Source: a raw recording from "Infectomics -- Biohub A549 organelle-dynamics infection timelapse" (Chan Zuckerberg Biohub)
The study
The archive films live human lung adenocarcinoma A549 cells carrying a fluorescent organelle reporter and a viral-infection biosensor, uninfected or infected with Zika or dengue virus, in 3D over time on Mantis, a label-free and light-sheet microscope. With this marker, 8 uninfected and 8 dengue fields were filmed.

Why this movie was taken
It is one field of that collection, made to follow organelles during infection; nobody chose it for what it shows. Dengue virus, MOI 5, well C2. Top panel: light-sheet fluorescence, green = SEC61B (endoplasmic reticulum), magenta = mCherry viral sensor. From general knowledge, not the record, such sensors are anchored in the endoplasmic reticulum and move to the nucleus when cut by the viral protease. Bottom panel: label-free phase of the same field, one plane. 125 frames, 10 min apart, from 4 to 24.67 h after infection (taking the archive's 'hours post perturbation' as the first frame); 0.189 µm per pixel. Fluorescence is a projection that may not span the cells' whole depth, with fixed contrast and gamma 0.7; the brightest parts can saturate. Bleaching, drift and focus are uncorrected.

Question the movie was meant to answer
Do the endoplasmic reticulum marker, the sensor signal and the cells' shape change after dengue virus is added, and if so when and in which cells?

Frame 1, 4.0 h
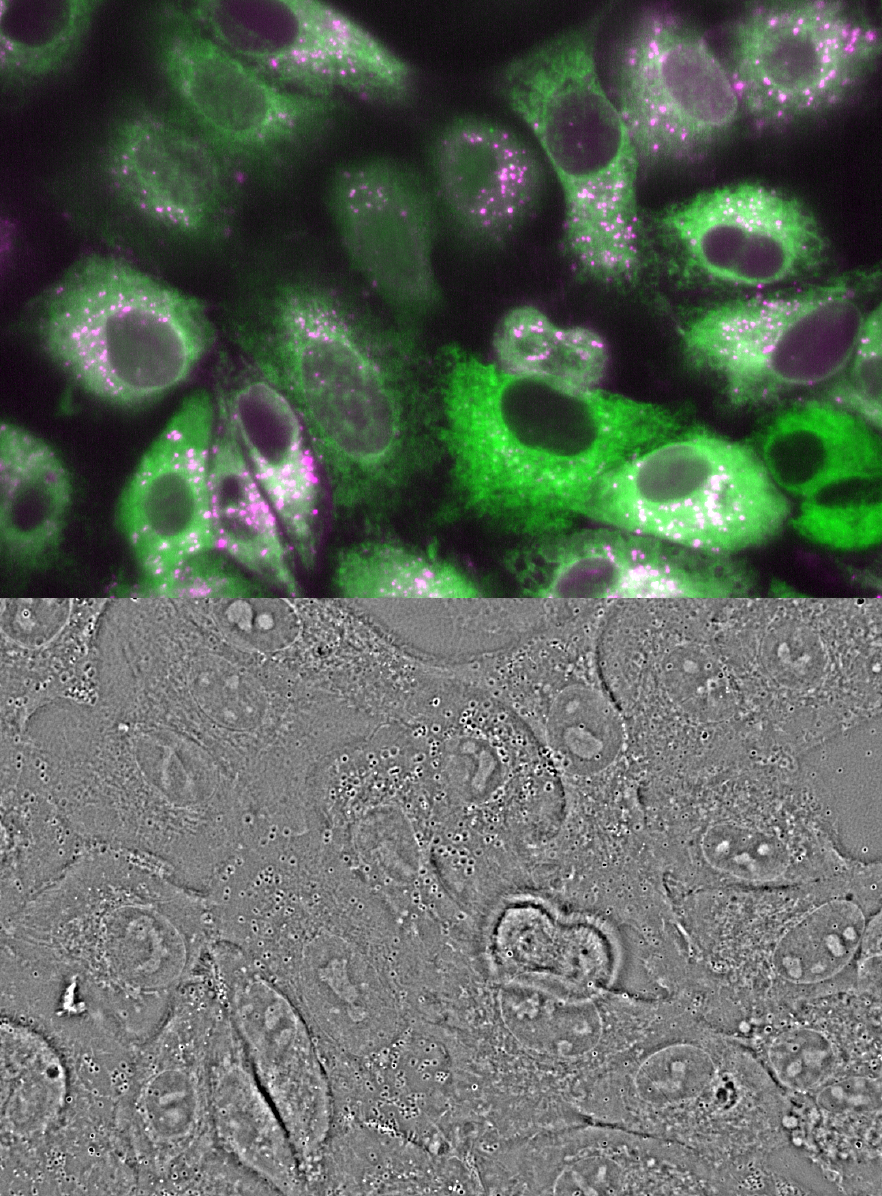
These A549 cells are lung epithelial cells whose endoplasmic reticulum (ER) is marked by SEC61B, a subunit of the channel that feeds new proteins into the ER. Dengue depends on this organelle: in other work, its RNA is translated there as one polyprotein, cut partly by the viral NS2B-3 protease, and ER membrane is remodelled into replication compartments. If the sensor has the usual design, that protease would free mCherry to enter the nucleus, so the experiment tests when each cell makes working protease and whether its ER and shape then change.

At 4 h the population looks healthy and shows no clear infection response. SEC61B forms a nuclear envelope rim and a reticulum that is dense around the nucleus and lacy at the edges, while phase shows flat, spread cells with distinct nucleoli. Reporter levels vary greatly between neighbours, probably from uneven expression. The sensor is mostly in perinuclear puncta, perhaps lysosomes or aggregates holding mCherry, and several nuclei carry a faint haze. That haze is best treated as baseline, since little protease is expected this early, and projection can add signal from above or below the nucleus. One rounded, two-lobed pair is probably finishing division, so cells are still cycling.

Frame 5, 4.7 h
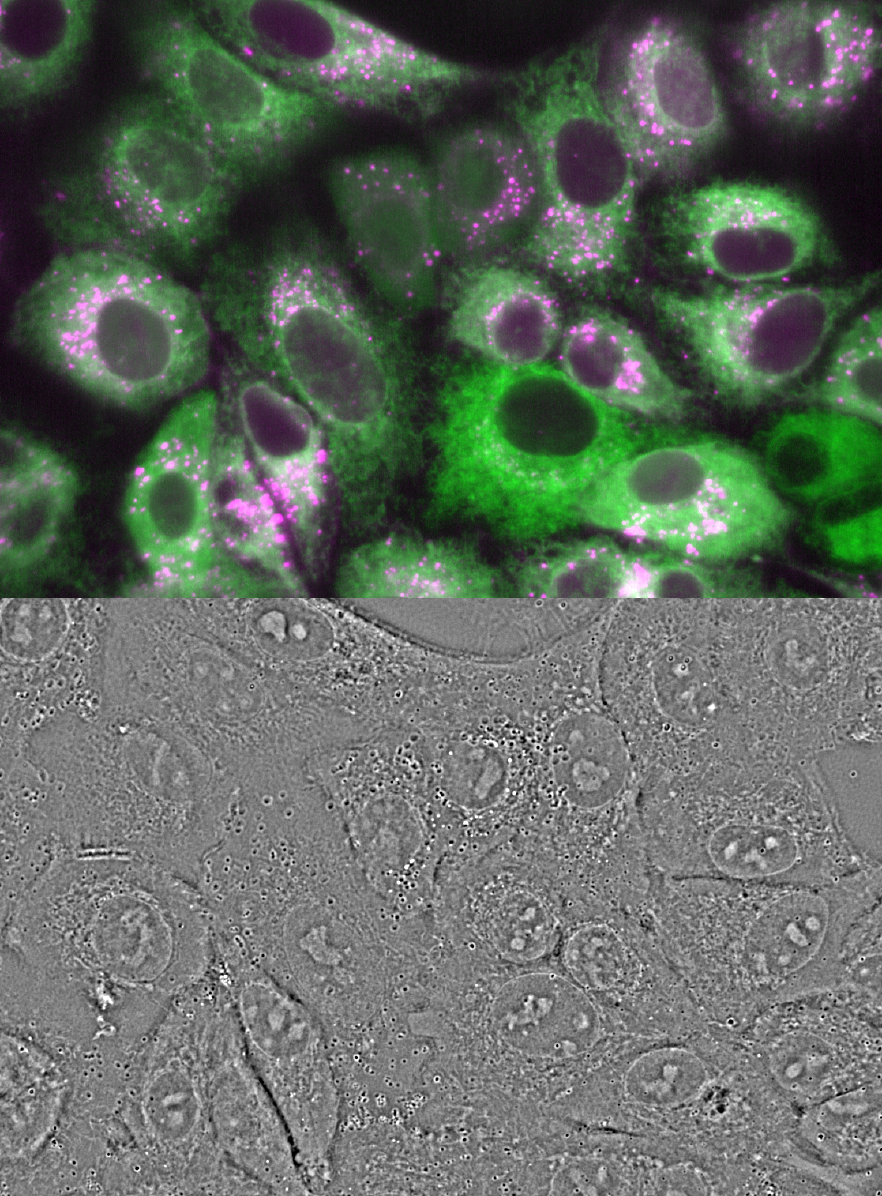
The rounded pair was indeed finishing mitosis. Its two lobes separate into round daughters by 4.2 h, then flatten within about 10 min and keep spreading to 4.7 h, as the cells probably regain adhesion and rebuild their cortex. SEC61B-marked ER again surrounds clear nuclei by 4.3 h, and nucleoli are visible in phase by 4.7 h, so nuclear envelopes have reformed and ribosome production is probably restarting. Both daughters inherit sensor puncta, which gather beside the new nuclei, perhaps as microtubules carry lysosome-like compartments back toward the centrosome.

The daughters' nuclei also carry a sensor haze. This resembles the haze in undivided neighbours, and any free mCherry with a nuclear localization signal would be re-imported after mitosis, so it is not evidence of viral protease. Elsewhere puncta shuffle and cells shift slightly, but ER, nuclear sensor and cell shape show no sustained change. A division completed at 4–5 h says little about whether these cells are infected.

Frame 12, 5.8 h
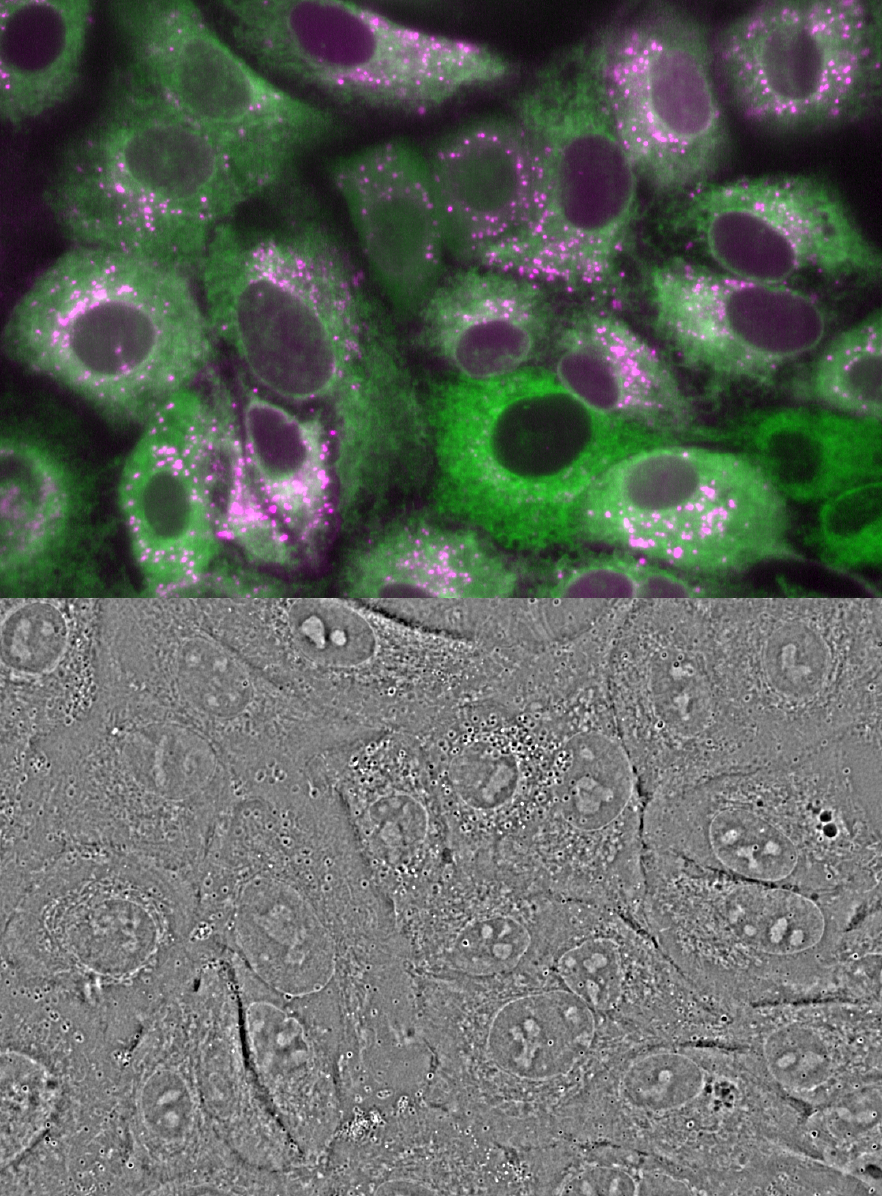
The daughters continue settling into interphase. In one, the sensor puncta stay packed beside the nucleus until about 5.0 h, then spread somewhat into the cytoplasm on the side away from its sister. The larger neighbour above them also loosens its compact perinuclear group into a broad scatter from about 5.3 h. If these are lysosome-like compartments, motors are probably carrying them outward along microtubules; ordinary positioning or a nutrient response could do this without infection.

A cell on the right side of the group changes too. ER indents its nucleus in the SEC61B signal until about 5.2 h, and the notch is gone by 5.3 h. Phase shows an oval nuclear outline throughout, so an ER-filled groove outside that plane probably opened while the nucleus kept its overall shape. By 5.5 h dark round bodies appear beside it in phase, matching gaps in the SEC61B signal, so they displace ER. Their contrast is opposite to that of the dense nucleoli, which favours fluid-filled vacuoles such as macropinosomes or swollen endosomes over lipid droplets. An uninfected cell of this line carries a similar body, so nothing ties them to dengue.

No nucleus gains sensor beyond baseline in a sustained way, and the ER keeps its reticular form, so there is still no sign of protease activity at 5.8 h.

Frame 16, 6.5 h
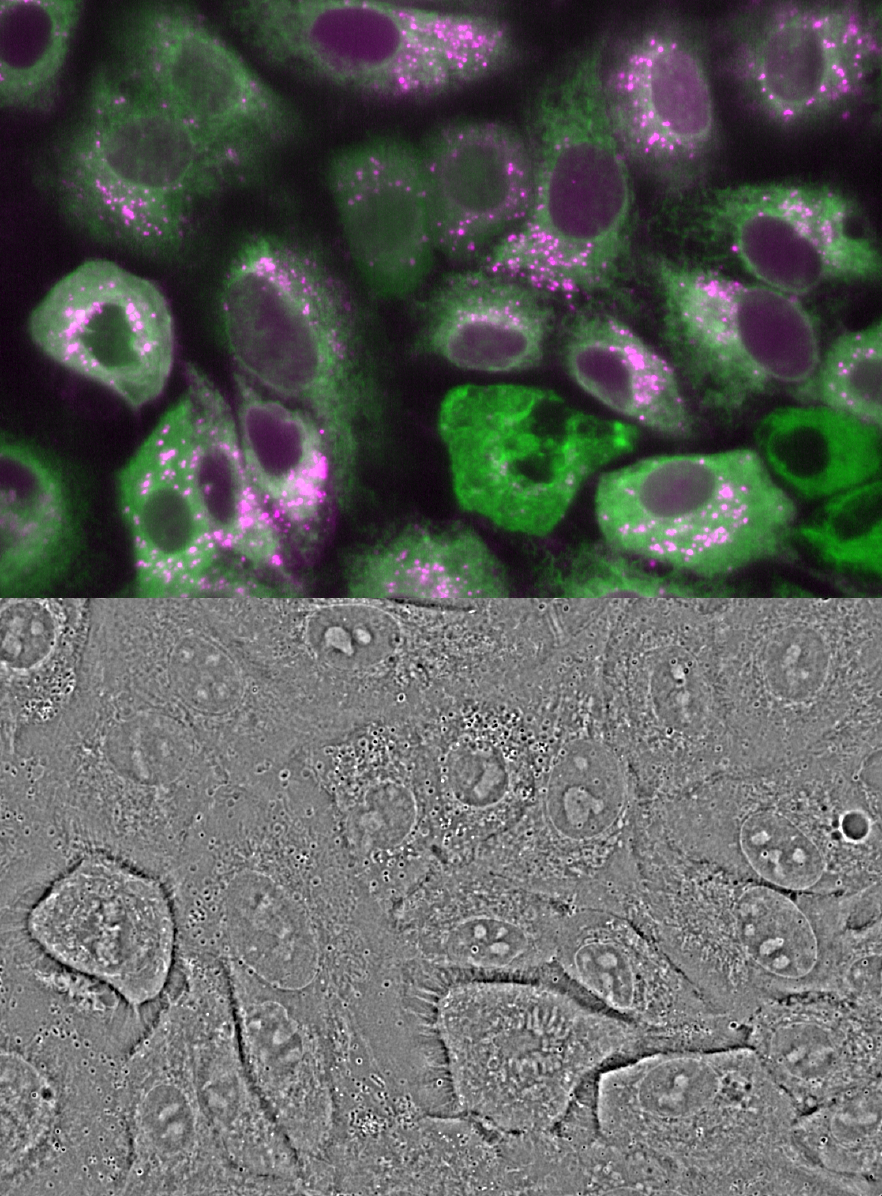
Two cells enter mitosis almost together: the one with the strongest SEC61B signal and a rounder neighbour on the left. Both still have oval, ER-free nuclei at 6.3 h, but by 6.5 h their nuclear envelopes have broken down. Their smooth nuclear outlines and nucleoli are gone in phase, short rod-like chromosomes lie at the centre, and SEC61B-marked ER pushes into the former nuclear space. Both cells also shrink inward, leaving thin retraction fibres, as adhesions let go and the cortex probably stiffens. The left cell's faint nuclear sensor haze is already fading at 6.3 h, while its ER-free zone is still oval, and is gone by 6.5 h. Soluble mCherry probably leaks out as the envelope first becomes permeable, before its outline visibly collapses, while the puncta stay around the chromosomes. This shape and ER change is therefore mitotic, not a dengue effect.

In the right-hand cell with dark bodies, the cluster gives way between 6.3 and 6.5 h to one large body that excludes ER. Fusion of fluid-filled endosomes or macropinosomes would explain this. No interphase nucleus clearly gains sensor.

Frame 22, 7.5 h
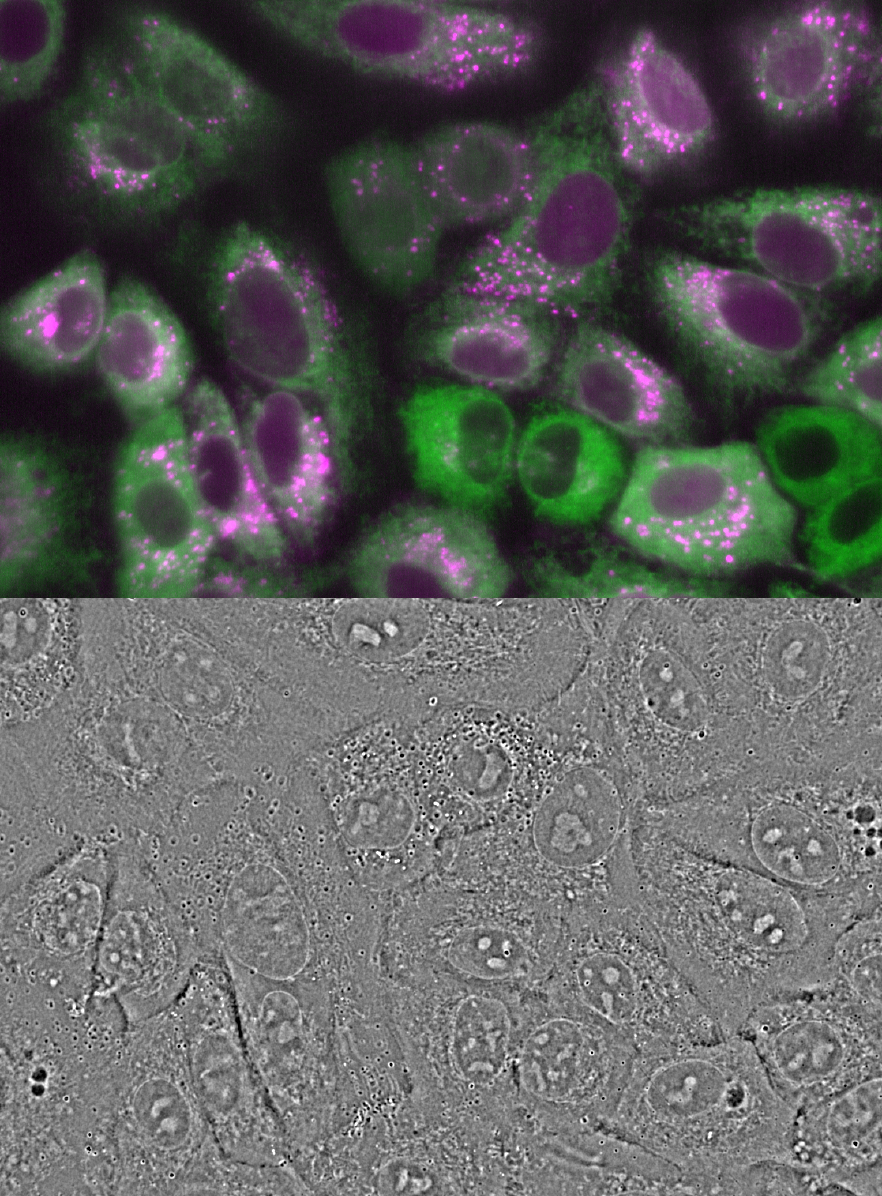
Both mitotic cells finish dividing and rebuild interphase organization, so any early virus in them has not blocked the cell cycle. At 6.7 h both are round, with SEC61B-marked ER excluded from a central chromosome zone. The left cell has split by 6.8 h, while the strong SEC61B cell is still furrowing, presumably as an actomyosin ring constricts between its separating chromosomes. Its daughters are apart and flattening by 7.0 h. Their narrow ER-free zones then widen into rounded nuclei with ER rims, and nucleoli are visible in phase by 7.5 h, consistent with envelope closure, nuclear import and chromatin decondensation.

The left daughters inherit the sensor puncta and regain a nuclear haze, supporting re-import of baseline mCherry rather than viral cleavage. In the right-hand cell with dark bodies, the large ER-excluding body shrinks among several smaller ones by 7.3–7.5 h, so the earlier apparent fusion was not a stable endpoint; fluid-filled vacuoles may be dividing. Nuclear sensor drifts up by roughly a quarter to a third between 6.2 and 7.5 h in a few undivided cells, including the flat central cell and the puncta-rich cell beside the strong SEC61B sisters. That is a first hint, but too small to separate from baseline variation.

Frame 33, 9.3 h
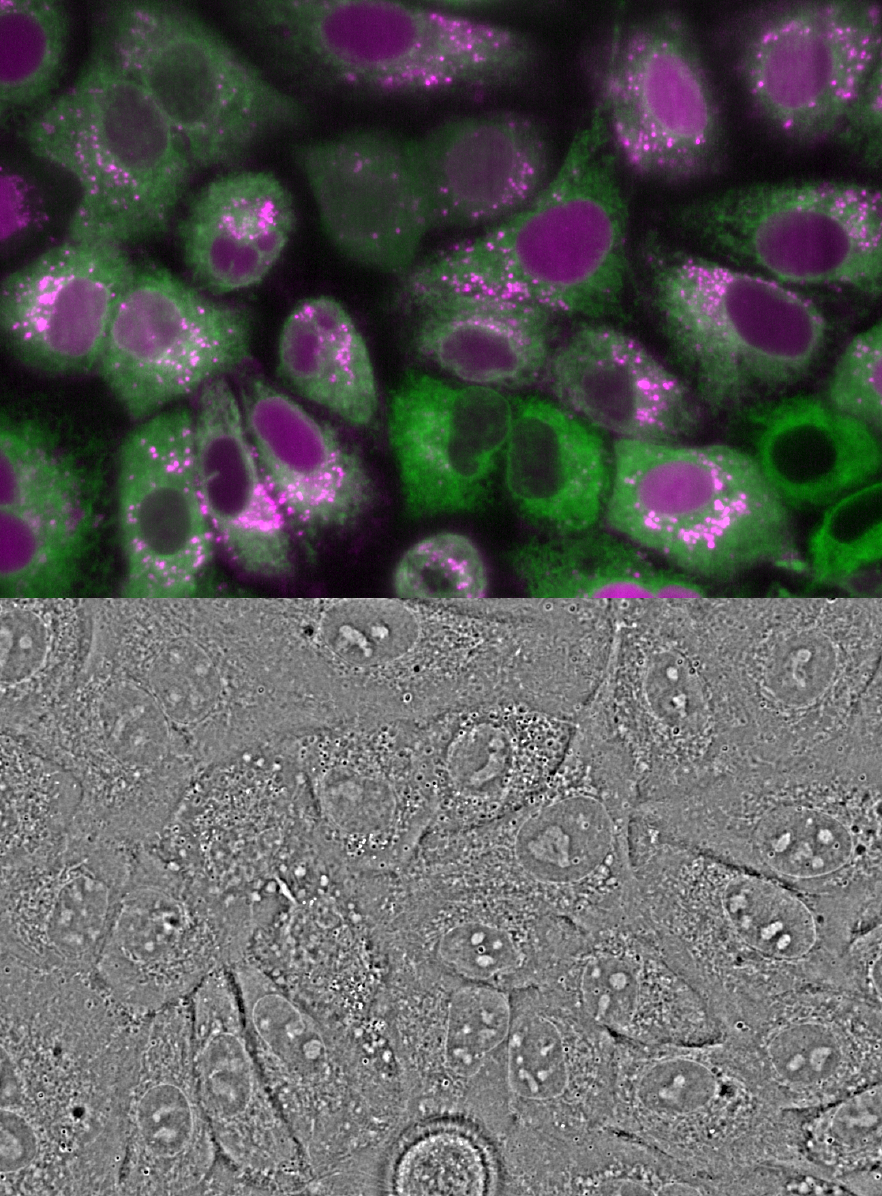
Another cycling cell divides, and the first convincing rise in nuclear sensor appears. The large cell above the narrow pair still has an intact, sensor-containing nucleus at 8.5 h. By 8.7 h its envelope is gone, SEC61B-marked ER surrounds a central chromosome zone, and a long trailing tail still anchors it. It is furrowing at 9.0 h and split by 9.2 h; both daughters have inherited puncta, and their lobed nuclei already hold sensor haze, probably baseline mCherry re-imported as envelopes reseal. A cell at the lower edge has rounded by 9.2 h, probably entering mitosis.

Among undivided cells, the puncta-rich cell beside the strong SEC61B sisters gains most, its nuclear signal rising from about 0.27 to 0.45 of full display range between 7.5 and 9.3 h. The right-hand narrow cell nearly doubles over the same interval, mostly from about 8.5 h, while its immediate neighbour stays dark; the inner upper-right cell and the flat central cell also climb. Nuclei of an uninfected field, filmed the same way, lose signal over these hours, so early protease cleavage is the best explanation. In U2OS cells with a comparable ER-anchored sensor, dengue-driven nuclear entry also begins near 8 h (PMC9640912). The ER remains reticular, without clear infection-related remodelling.

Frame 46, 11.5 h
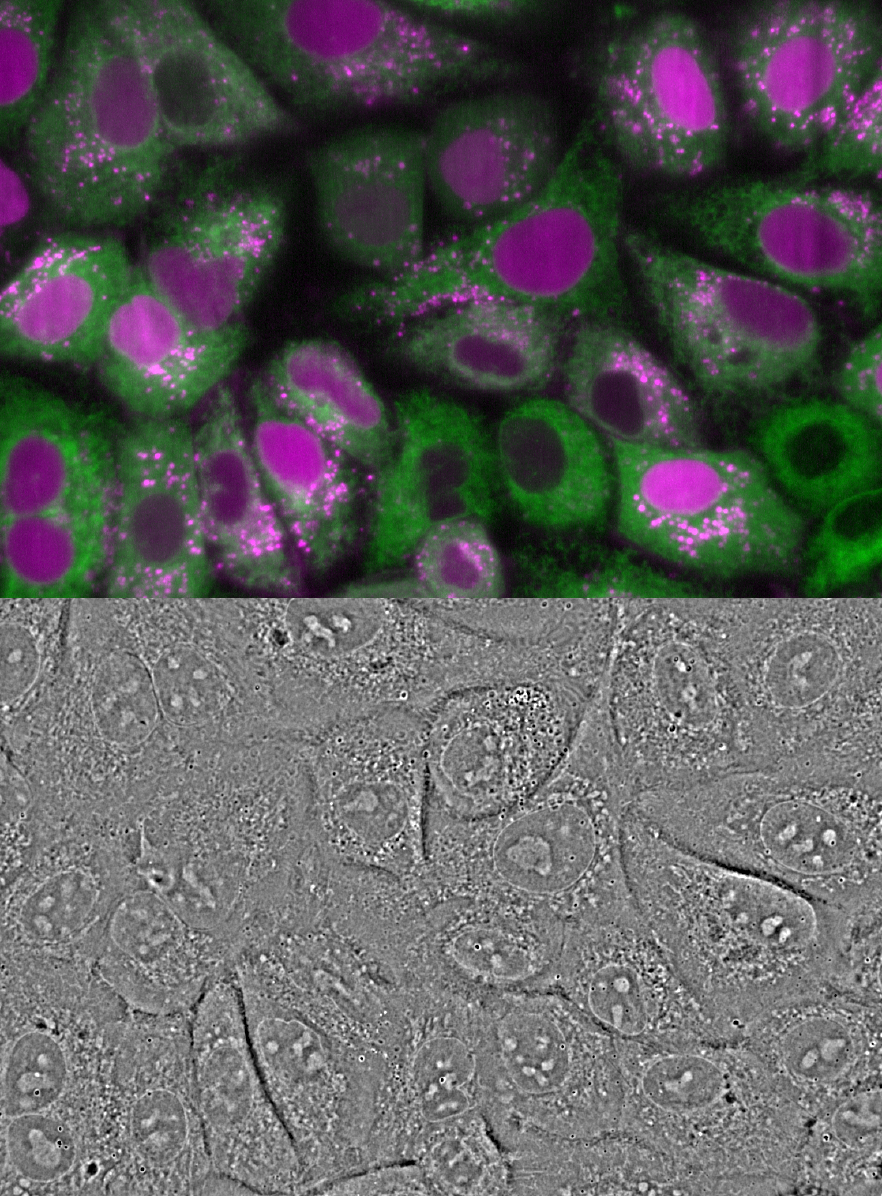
The selective nuclear sensor rise continues, making early dengue protease activity likely in many cells. It climbs gradually in the puncta-rich cell beside the strong SEC61B sisters, now among the brightest, and in the right-hand narrow cell, both upper-right cells and the left-hand pair, which are the daughters of the left cell that divided at 6.8 h. The left narrow cell has abundant puncta but still only a dim nucleus, and the SEC61B sisters also stay dim, so puncta load alone does not predict the rise. A sustained gain over two hours makes brief focus shifts unlikely. Rising expression or leaky cleavage is also unlikely, because in an uninfected field nuclei of the same reporter line fade slightly over these hours despite abundant puncta. Puncta persist here, and the ER stays reticular with cells well spread, so any cleavage precedes obvious remodelling.

The lower-edge cell completes division by 9.7 h, and its visible daughter has a sensor-containing nucleus by 10.0 h. The earlier daughters' lobed nuclei merge into fuller outlines by 10.0 h, though they remain irregular, as the cells flatten.

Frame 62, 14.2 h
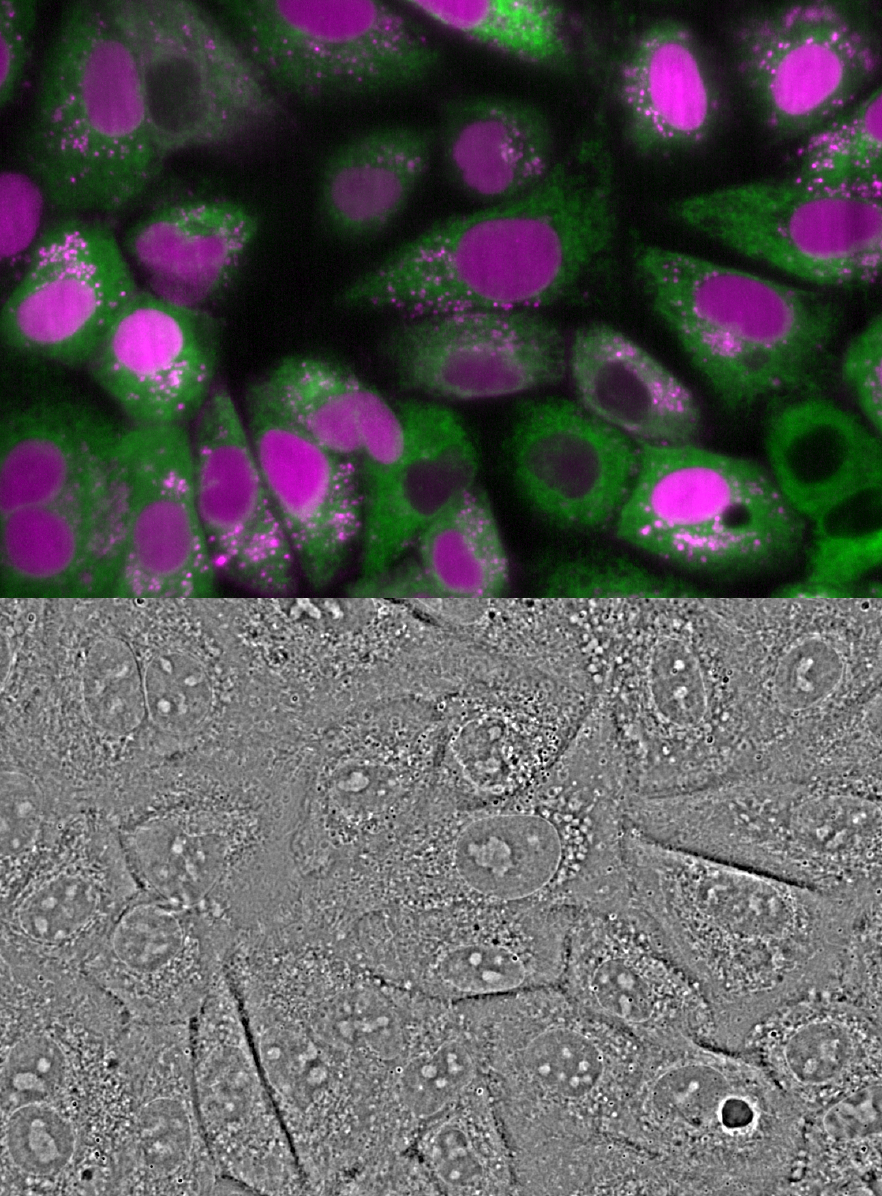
Viral protease activity probably now spans much of the population, with cells starting at different times. Nuclear sensor keeps climbing in the early responders (the upper-right cells, the left-hand pair, the puncta-rich cell), while the flat central cell levels off. Cells that lagged join them: the left narrow cell, its left neighbour and, more weakly, the small upper-middle cell. The SEC61B-bright cells and one puncta-rich daughter of the 4 h division near them keep dark nuclei. That daughter has sensor to cleave, so it may be uninfected or later; the SEC61B-bright cells show few or no puncta, so their reporter may simply be too scarce to register infection. Puncta thin out in some responders, though how they relate to uncleaved sensor is unclear.

ER shape gives no clear sign of viral remodelling. Beside the right-hand narrow cell, a daughter of the 9 h division keeps SEC61B and puncta gathered on one side, as it has since its nucleus reformed, and that nucleus is bent into a kidney shape by 14.2 h. Ordinary crowding of ER and organelles around the centrosome would explain this, since several uninfected cells have equally indented nuclei beside ER and puncta.

In the puncta-rich responder, a body about 5 µm wide enlarges from 11.8 h and excludes ER and sensor, probably a fluid-filled vacuole. Uninfected cells form such bodies too.

